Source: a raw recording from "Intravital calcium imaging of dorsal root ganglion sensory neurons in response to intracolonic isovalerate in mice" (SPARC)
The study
The authors image the L6 dorsal root ganglion, exposed by laminectomy, in living, isoflurane-anaesthetised NaV1.8-GCaMP6s mice of both sexes. They test whether isovalerate (200 μM), delivered into the colon through a rectal catheter, affects sensory neuron activity, and whether serotonergic signalling is involved; a separate group gets the 5-HT3 antagonist alosetron 10 minutes beforehand.

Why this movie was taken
It is one of many recordings, from 16 female and 22 male mice, made at baseline and after enema. This mouse belongs to the isovalerate group without alosetron. Which protocol step this file covers, and when or whether the enema is given during it, is not recorded. Grey is GCaMP6s in NaV1.8 neurons (brighter when calcium rises). Single confocal view, 372 frames over about 377 s (about 1 frame per second), 1.66 µm per pixel, so about 850 µm across. Frames are lightly smoothed, gamma 0.7, with one contrast for the whole movie; movement is not corrected, so tissue shifts or focus changes can alter brightness. The recording was not chosen for what it shows and may be uneventful.

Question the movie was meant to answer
Does calcium signal in individual ganglion neurons change during the recording, and if so in which cells, when, and for how long?

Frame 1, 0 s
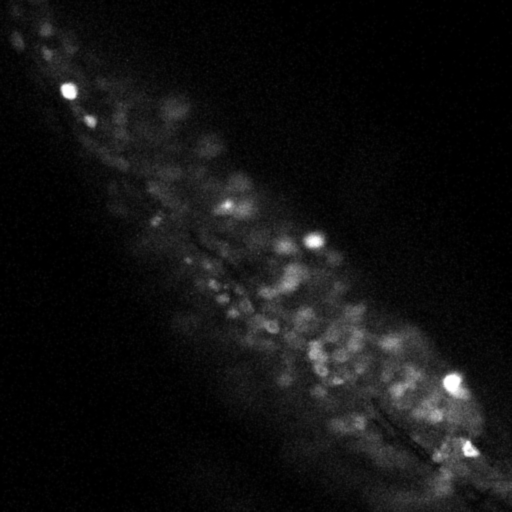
The L6 ganglion holds the cell bodies of sensory neurons whose single axon splits, one branch to peripheral tissue and one to the spinal cord. In NaV1.8 neurons, mostly nociceptors, spikes that reach the soma open voltage-gated calcium channels; GCaMP6s brightens and then fades over a second or more, so it reports firing rather than single spikes. Only a minority of L6 neurons supply the colon; the rest serve skin, muscle and other pelvic organs. In other work, isovalerate activates enterochromaffin cells, whose serotonin excites nearby afferents through 5-HT3 receptors. The experiment asks whether that signal reaches these somata.

At the start most labelled neurons look to be at rest: dozens of dim somata, roughly 15–30 µm across, crowd the ganglion's wider end and thin out along its length. Several are rings with a dark centre, as expected when GCaMP stays in the cytoplasm and out of the nucleus. A few scattered neurons are far brighter, including one in the sparse end and three along the ganglion's edge. One frame cannot say whether they are firing, express more sensor, or are injured and calcium-loaded. The dark channel through the dense end is probably a blood vessel.

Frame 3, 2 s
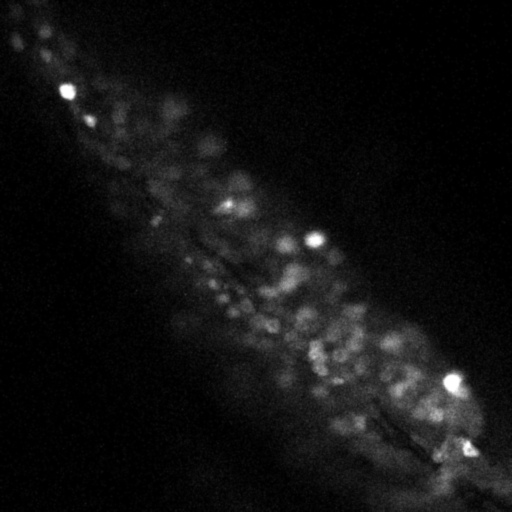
One neuron is already changing: the bright soma at the ganglion's wide end loses about an eighth of its signal in these two seconds. It and the somata touching it move by less than half a micrometre, and those neighbours do not dim, so a real calcium fall is likelier than a focus change. A burst that ended around the start of the recording would fit, with pumps and exchangers now clearing the calcium; two seconds is too short to tell whether firing has stopped. The other three bright neurons show no comparable fall, although two of them are so close to the display limit that a small decline would be hidden.

The dim somata hold their resting level. What changes among them is shared by neighbours: they shift by a micrometre or two and some rings blur or sharpen, as when the ganglion moves slightly through the focal plane, probably with breathing. Real activity should instead change one soma while those beside it stay as they were.

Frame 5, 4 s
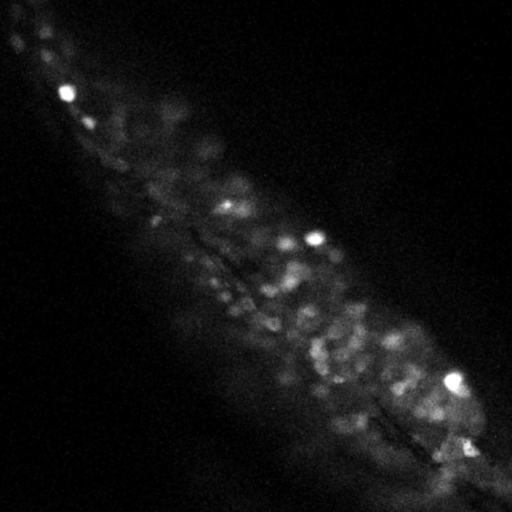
The wide-end neuron keeps losing calcium: its signal is now about a quarter below where it began, and a dimmer centre shows inside the soma. The cells touching it do not dim with it, so this looks like clearance continuing over several seconds, as GCaMP6s would report after a burst, rather than a constant sensor-rich or calcium-loaded soma. The other three bright neurons show no fall of their own. The one in the sparse end dips a little, but its whole neighbourhood shifts by about 3 µm at the same time.

No resting soma brightens on its own. The small differences run through groups of neighbours: in the dense region some rings lose their dark nuclear centre while others gain contrast, and small somata on the opposite flank shift by about 3 µm and dim slightly. The optical plane is probably cutting these cells at a different depth. The dark channel can now also be followed farther toward mid-ganglion, between rows of somata, which fits a vessel coming into the plane.

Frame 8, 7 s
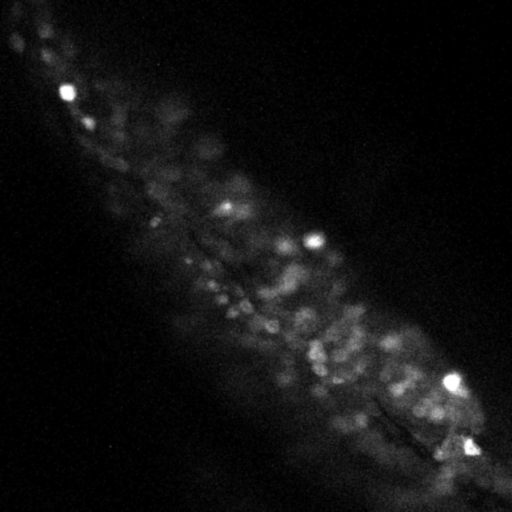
The wide-end neuron fires again. After falling for four seconds its signal jumps by about a quarter within one second, at 5 s, and by 7 s it is back at its starting level with its dim centre filled in. The somata touching it become dimmer over the same seconds, so the shared focus change runs the other way and a new calcium entry is the better reading. This neuron therefore seems to be firing in repeated bursts rather than emptying one load of calcium. A small ring-shaped neuron on the flank beside the presumed vessel also rises, by about 40% at 6 s, and is already fading at 7 s; the flank is moving, so this is probably but not certainly a brief burst.

The rest of the ganglion stays at rest while it flexes. Small flank neurons turn crisper and larger somata across the channel soften as both groups shift by about 4–5 µm, whereas the bright neuron in the sparse end barely moves. The bright neuron midway along the edge looks dimmer and softer, but its neighbour blurs with it, which points to focus.

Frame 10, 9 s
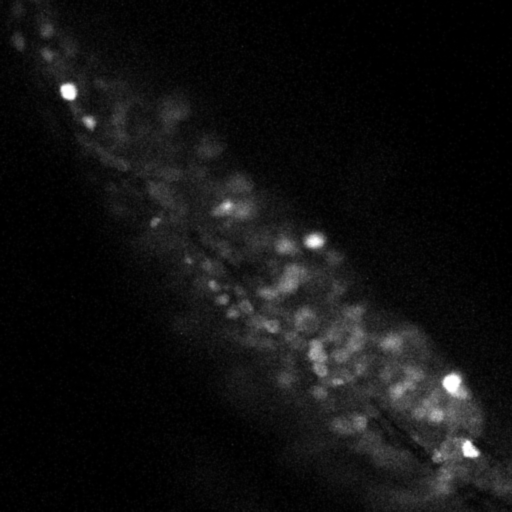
The wide-end neuron is still firing: at 9 s its signal reaches its highest level so far, about 45% above the low point at 3–4 s. It falters slightly at 8 s and recovers within a second, and its centre fills in again as it does so. Each filling goes with a brighter soma, and this last one partly exceeds the display limit, so the dim centre is probably a thinner or nuclear part of the cell that shows only when calcium is lower. The cell moves about 3 µm with its surroundings, but the somata beside it do not brighten to match. Renewed bursts adding calcium faster than pumps and exchangers remove it would give this climb.

The flank neuron that brightened briefly has settled back, and no other resting neuron shows a rise of its own. The bright neuron midway along the edge stays steady. The tissue keeps flexing: the pair of somata beside the presumed vessel becomes better defined while some small flank neurons lose their clear rings, and the channel looks broader, probably because the vessel is cut at another depth.

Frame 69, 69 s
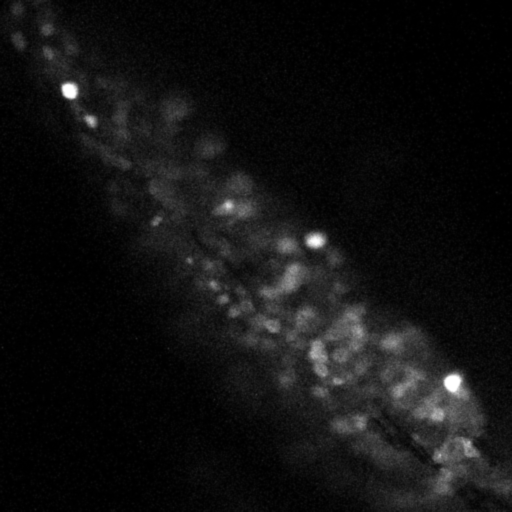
The wide-end neuron slides out of its high-calcium state. From its peak at about 9 s it falls in steps, with renewed rises at about 19 and 25 s, and is near its neighbours' level by about 35 s; the fading of these repeated bursts is what calcium clearance between bouts of firing would look like. It then fires one more burst at 53 s, which decays with a time constant of about 5 s, and is quiet again at 60–69 s. Its early brightness therefore came mostly from raised calcium, not from high sensor content.

Other neurons fire too. In the curved pair inside the mid-edge bright cell, the outer soma nearly doubles its signal within two to three seconds and stays raised at about 12–22, 38–46 and 62–73 s, while the inner soma only ripples with tissue motion. A dense-cluster neuron fires at 29–33 s, the small flank ring neuron at 15 and, more strongly, at 62 s, and a large soma at the top of the dense cluster starts a brief rise at 69 s. These cells act at different times, so this looks like independent ongoing activity; nothing ties it to isovalerate. The other three bright neurons hold their signal, so their cause stays open.

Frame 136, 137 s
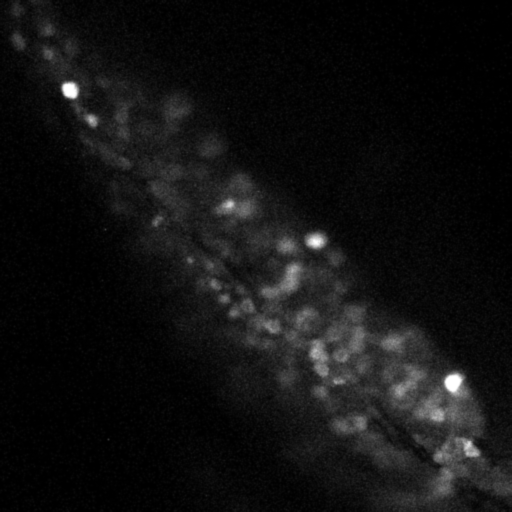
The wide-end neuron is firing in separate bursts. It brightens at 83 s, more than doubles at about 103 s, and starts another rise at 136–137 s, each time within a second or two and, after the large burst, decaying with a time constant of about 4 s. The brighter side seen in it at 137 s is this new burst, since the somata touching it do not brighten. Between bursts it rests near its neighbours' level.

The curved pair's outer soma stays silent from about 75 s, its calcium sinking slowly, until a new bout at 134 s more than doubles it. The flank ring neuron fires small bursts, clearest at 72, 84, 119 and 137 s; a neuron inside the dense cluster fires once at 86–95 s and a dim one near the curved pair at about 127 s. The large soma at the top of the dense cluster is dimmer at 137 s because the 69 s frame caught it at the peak of a burst that faded within about four seconds. No two of these neurons keep time with each other, which argues against a shared stimulus.

The other three bright neurons have held most of their signal for over two minutes. Such constancy makes high sensor content or calcium loading more likely, though two of them are too bright on this display to judge.

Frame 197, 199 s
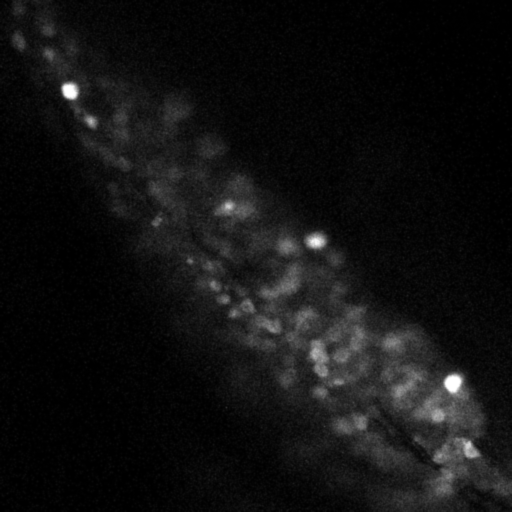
Activity continues in several neurons, and the wide-end cell enters its longest bout since the early one. After a small burst at 169 s it starts firing at 194 s and is still raised at 199 s, brightening again at 198 s before the previous rise has cleared, so calcium is being added every few seconds. The somata touching it do not follow.

The curved pair's outer soma has just been through its longest bout, raised from about 150 to 180 s at roughly twice its resting level. Its dimmer look at 199 s compared with 137 s is therefore a real calcium fall: both bouts have ended. Single short bursts appear in scattered cells: the flank ring neuron and a dim soma below the dense cluster at about 150 s, a large soma near the wide end at 155 s, a neuron in the cluster's upper part at 163 s, the large soma at the cluster's top at 177 s, and two well-separated neurons at about 182 s. The flank neuron fires again at 199 s. The bursts last seconds, as expected for a few spikes reaching a soma, and are not shared across the ganglion, so nothing here looks like mass recruitment by a colonic stimulus.

The other three bright neurons persist past three minutes, which adds to the case for high sensor content or calcium loading.

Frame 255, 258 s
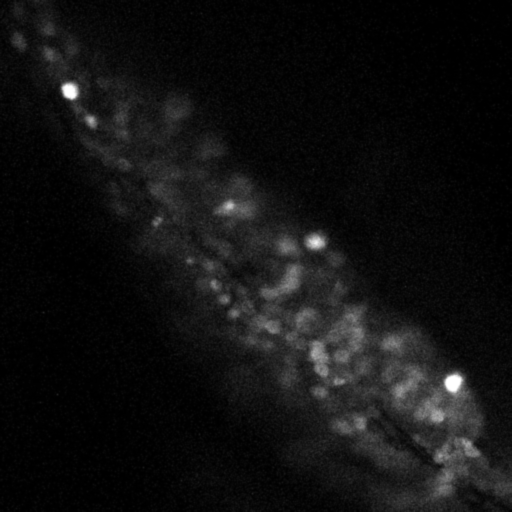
The wide-end neuron finishes its bout and falls silent. Its calcium peaks again at about 201, 204 and 208 s, a few seconds apart, then decays to near its neighbours' level by about 213 s and stays there to 258 s. The tissue was cycling about every 8 s, so a rhythm of 3–4 s is unlikely to be motion. The dim state at 258 s is a true resting level, reached by clearance over several seconds once firing stopped.

The curved pair's outer soma has become more restless, with bouts at 207–213 and 238–241 s, a smaller one at about 230 s, and a new rise that begins at 258 s. That rise is why the pair regains definition in this frame. The large soma near the wide end fires again at 216 s, the flank ring neuron at 223 s and a dim neuron beyond the vessel at 205 s. The large soma at the top of the dense cluster starts a small burst at 258 s.

The other three bright neurons persist past four minutes; the mid-edge one flickers with motion and is slowly losing signal, by about a seventh since the start, not much more than its surroundings lose. Different neurons firing at different times still look like ongoing afferent activity rather than one response to isovalerate.

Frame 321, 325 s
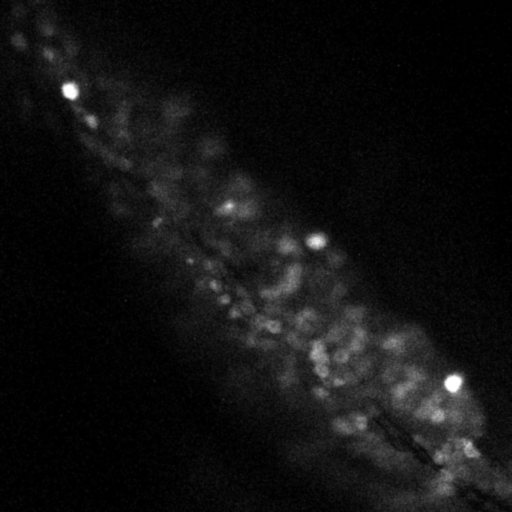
Two touching neurons in the upper part of the dense cluster fire together at about 267 s, the clearest event in resting cells so far. The upper soma roughly triples its signal within a second, the one below it nearly doubles and peaks about a second later, and both fade within about ten seconds. The lower one fires again at 280 s without its partner, so the two are separate cells. They could share an input, or one could excite the other through the satellite glia between them; in other work some mouse DRG neurons are dye-coupled to the glia around neighbouring neurons (PMC9916822). One joint event cannot decide.

The wide-end neuron fires at 260, 282–286 and 304 s and starts again at 323 s; at 325 s its calcium is raised, while the somata touching it are not. The curved pair's outer soma is active more often, in bouts at about 258–268, 288–308 and 313–322 s. Single bursts appear in the large soma near the wide end at 261 s, a neighbouring wide-end neuron at 281 s, a cell at the dense cluster's inner edge at 281 and 292 s, the flank ring neuron at 284 and 298 s, and a dense-cluster neuron at 322 s.

The other three bright neurons persist past five minutes. Without enema timing this busier stretch cannot be tied to isovalerate.

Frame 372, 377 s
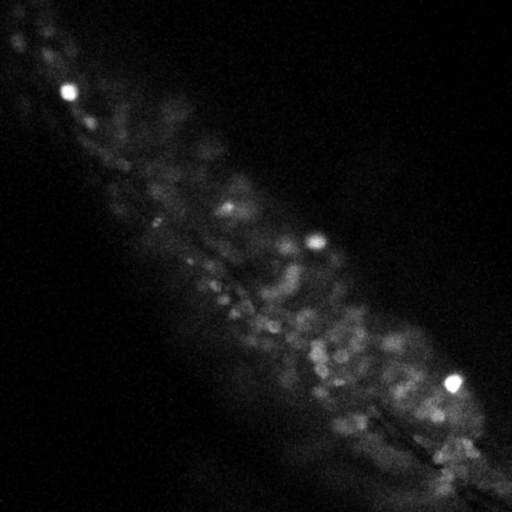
The wide-end neuron fires its last bursts and settles. The rise under way at 325 s peaks at 327 s and is gone by about 333 s; another burst at 359 s fades over about 7 s, and the cell is at its resting level at 377 s. Each rise takes a second or two and then decays smoothly over several seconds, while the soma beside it only ripples with tissue motion, so these are calcium transients and not shifts in optical section.

The curved pair's outer soma is quiet at about 330–340 s, then fluctuates at a raised level from about 350 s to the end, with peaks near 351, 367 and 375 s. The flank ring neuron gives a small burst at 352 s. No other neuron shows a clear rise in this stretch.

The three bright neurons persist to the end of the recording, the mid-edge one about a fifth dimmer than at the start, so high sensor content or calcium loading remains likelier than a response.

Over the whole recording many neurons in different parts of the ganglion have fired brief bursts, and a few have done so again and again, with no moment when most of them join in. Without enema timing or proof that any of these cells supplies the colon, this activity neither supports nor excludes an effect of isovalerate.

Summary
In L6 NaV1.8 neurons, firing opens calcium channels in the soma; GCaMP6s brightens, then fades as pumps and exchangers clear the calcium. About sixteen labelled neurons show such transients here, while most stay at rest.

Three are active repeatedly. The wide-end neuron begins in a high-calcium state, is renewed by bursts at about 5–9, 19 and 25 s, and is near baseline by 35 s. It then bursts at about 53, 83, 103, 137, 169, 194–210, 260, 282–286, 304, 323–328 and 359 s, decaying each time with a time constant of about 3–5 s. The outer soma of the curved pair inside the mid-edge bright cell has bouts at about 12–22, 38–46, 62–73, 134–140, 150–180, 207–213, 238–241, 258–268, 288–308 and 313–322 s, and again from 350 s. A small flank ring neuron bursts more than ten times.

About a dozen others fire once or a few times, including two touching neurons together at 267 s. Three bright neurons persisted throughout, probably through high sensor content or calcium loading.

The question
Yes, calcium changes in individual cells. Rises take one to three seconds; single bursts last roughly 3–10 s and bouts up to 30 s (compare frames at 0 and 69 s for the wide-end cell, 258 and 269 s for the touching pair). Bursts in the less active cells are spread through the recording without clear clustering, and no moment recruits most neurons. Very dim or saturated cells could hide events. Another recording of this ganglion has a similar number of active cells, so the number alone is no sign of a response. Without enema timing or evidence that these cells supply the colon, the movie does not show whether isovalerate affects them.

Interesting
1. The wide-end neuron's bursts recur mostly every 20–35 s, and within the 194–210 s bout every 3–4 s. Its activity does not track the curved pair's outer soma, so they probably have separate drives: spontaneous bursting, or input from contractions of the bladder or colon. I am confident of the transients, but the cause is a guess. Retrograde labelling, organ-pressure recording and lidocaine on the nerve would test it. In other work 4.3% of DRG neurons were spontaneously active under ketamine–xylazine (PMC6625980); surgical exposure or a stimulus could raise that here.

2. Two touching somata fire within a second of each other at 267 s, yet the lower one also fires alone. Shared input, coupling through satellite glia and chance are all possible. Confidence in any one cause is low; longer recording and a gap-junction blocker would help.

3. Tissue motion repeats about every 10 s early, 8 s in mid-movie and 4 s late. Mice breathe faster than this, so one frame per second probably aliases breathing, and a small change in rate would alter the apparent period. Anaesthetic depth may have drifted. I am moderately confident; a respiration trace would test it.

4. The same three somata are also bright in the other recording of this ganglion, which favours a stable property of the cell. Two are saturated for much of the movie. Meanwhile a soma touching the brightest edge cell and one beside the curved pair each lose about half their signal over the recording, more than their surroundings. Slow calcium clearance or a slight tilt in focus could explain that. Raw intensities, high-potassium stimulation and ATF3 staining afterwards would help separate these.

